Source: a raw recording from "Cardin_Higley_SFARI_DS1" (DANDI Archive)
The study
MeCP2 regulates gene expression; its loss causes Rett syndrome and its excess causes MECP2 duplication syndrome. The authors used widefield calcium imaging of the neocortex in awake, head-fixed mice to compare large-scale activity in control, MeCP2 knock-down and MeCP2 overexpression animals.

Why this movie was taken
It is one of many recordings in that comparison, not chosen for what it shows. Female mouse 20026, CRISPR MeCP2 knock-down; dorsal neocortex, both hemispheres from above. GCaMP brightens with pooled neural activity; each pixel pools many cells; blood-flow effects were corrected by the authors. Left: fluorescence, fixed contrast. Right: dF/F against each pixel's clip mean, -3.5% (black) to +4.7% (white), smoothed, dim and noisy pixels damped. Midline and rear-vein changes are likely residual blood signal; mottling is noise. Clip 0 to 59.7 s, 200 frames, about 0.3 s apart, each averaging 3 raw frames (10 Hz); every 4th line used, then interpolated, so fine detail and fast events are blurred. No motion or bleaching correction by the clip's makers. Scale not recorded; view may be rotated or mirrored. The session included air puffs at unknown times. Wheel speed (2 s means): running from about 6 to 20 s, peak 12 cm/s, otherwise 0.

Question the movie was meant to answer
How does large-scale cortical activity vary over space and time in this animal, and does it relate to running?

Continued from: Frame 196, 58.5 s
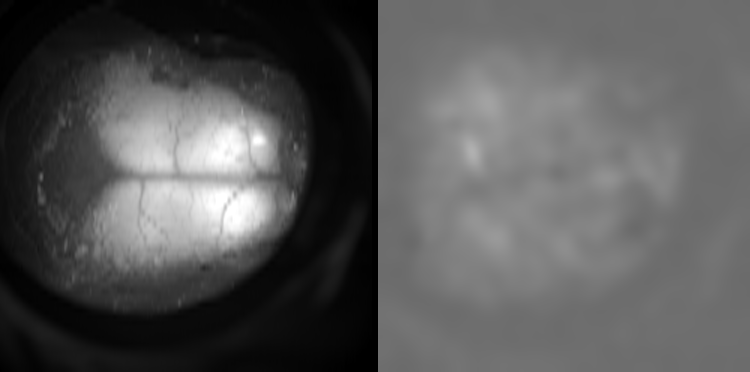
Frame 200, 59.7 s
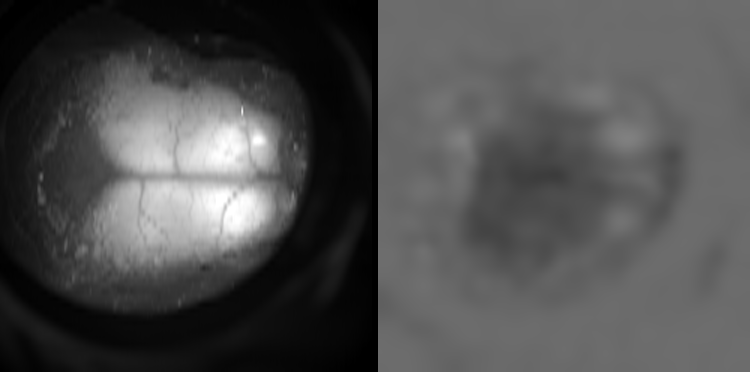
The dorsal cortex drops its broad rise into another shared lull and ends the clip with a frontal pair re-emerging. At 58.8 s both hemispheres are still above their means, and lateral frontal cortex has now caught up. By 59.1 s the interior has fallen slightly below its mean. Posterior medial cortex, probably retrosplenial, sinks deepest at 59.4 s, and by 59.7 s the lull is broad, lower in one posterior hemisphere. One frontal patch strengthens at 59.4 s, and its mirror partner becomes clear by 59.7 s, both slightly above their means.

With the wheel still, loss of thalamocortical or arousal drive probably quiets posterior and sensorimotor neurons, while recurrent excitation, licking or facial movement recruits the frontal pair. Residual blood signal may deepen the medial trough, but the rapid fall and opposing frontal rise favour neural change. This mouse's cortex thus shows bilateral, regionally shifting swings in running and rest; linking them to MeCP2 needs control animals.

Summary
The dorsal neocortex works as one coupled sheet: mirror areas of the two hemispheres rise and fall almost together. Thalamic and neuromodulatory drive probably moves both sides, callosal links help align them, and regional circuits shape each swing. After a mild posterior lull at 0 s that had spread by 1.8 s, both hemispheres rose from 5.4 s, just before sustained running. During running, activity stayed above its clip mean but came in bouts: paired limb sensorimotor peaks at 6.9 s, a broad surge from 8.7 to 9.6 s, a lopsided sensorimotor response at 12.3 s and paired posterior peaks at 15.0 s, with a low point at 17.1 s.

As running stopped, cortex fell below its mean by 20.7 s. At rest it cycled irregularly through deep shared lulls (23.1, 32.4, 36.6, 45.3, 54.0 s) and rebounds (34.5, 50.7, 58.5 s). A strong posterior surge at 42.3 s became a band spanning both hemispheres, then collapsed into a lull by 44.4 s. Lateral frontal cortex often departed from the rest, and a frontal pair was re-emerging at 59.7 s. Blood signal may have exaggerated the largest swings, but the picture did not shift with them. Because the run raised the clip mean, modest resting values below it need not be true suppression.

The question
The movie answers this partly. It clearly shows that activity varies over seconds or less, is mostly bilateral and shifts regionally: compare the global lull at 23.1 s, the near-mean state at 34.5 s and the frontal pair above a depressed interior at 59.7 s.

Activity is clearly related to running here. Pooled cortex averaged about 1.9% above its mean from 6 to 20 s and about 0.6% below it otherwise, and hardly any resting moment reached the running average. The match is one of state more than speed: activity sank close to its mean while the wheel averaged 10 cm/s (17.1 s), and the still mouse produced one large surge (42.3 s), so running is not required for high activity. The rise at 5.4 to 5.7 s came while the wheel still averaged 0, so arousal or preparation probably preceded sustained running. A control mouse's clip also rises with each run and falls below its mean afterward, so this relation is not special to knock-down. One run, 2 s wheel averages and unmarked air puffs prevent claims about cause. MeCP2's role cannot be judged from one animal.

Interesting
First, lateral frontal cortex uncouples from other areas, symmetrically on both sides: depressed at 37.8, 40.2 and 57.0 s and outlasting the interior at 51.9 s. The last two dips each came about a second before a posterior rise. It could follow licking or facial movement, or be sustained and released by local excitation and inhibition. I am fairly confident in the pattern, not the cause. Face video, then silencing this pair, would test it.

Second, the resting surge moved from lateral posterior cortex to a medial band (42.3 to 43.2 s), then fell below its mean (43.8 to 44.4 s). This could be visual-to-retrosplenial spread followed by adaptation or inhibition. Confidence is moderate for the sequence and low for mechanism, since blood could contribute. Puff times, pupil tracking and electrodes would help.

Third, the hemispheres sometimes differ by up to about 1%, as at 9.9, 12.3 and 41.7 s, and the weaker posterior side is not fixed (59.7 s). These differences are brief and small beside the shared swings. Lateralized movement or incomplete callosal coupling could explain them. Confidence is low to moderate; paw tracking and callosal silencing, compared across genotypes, would test it.

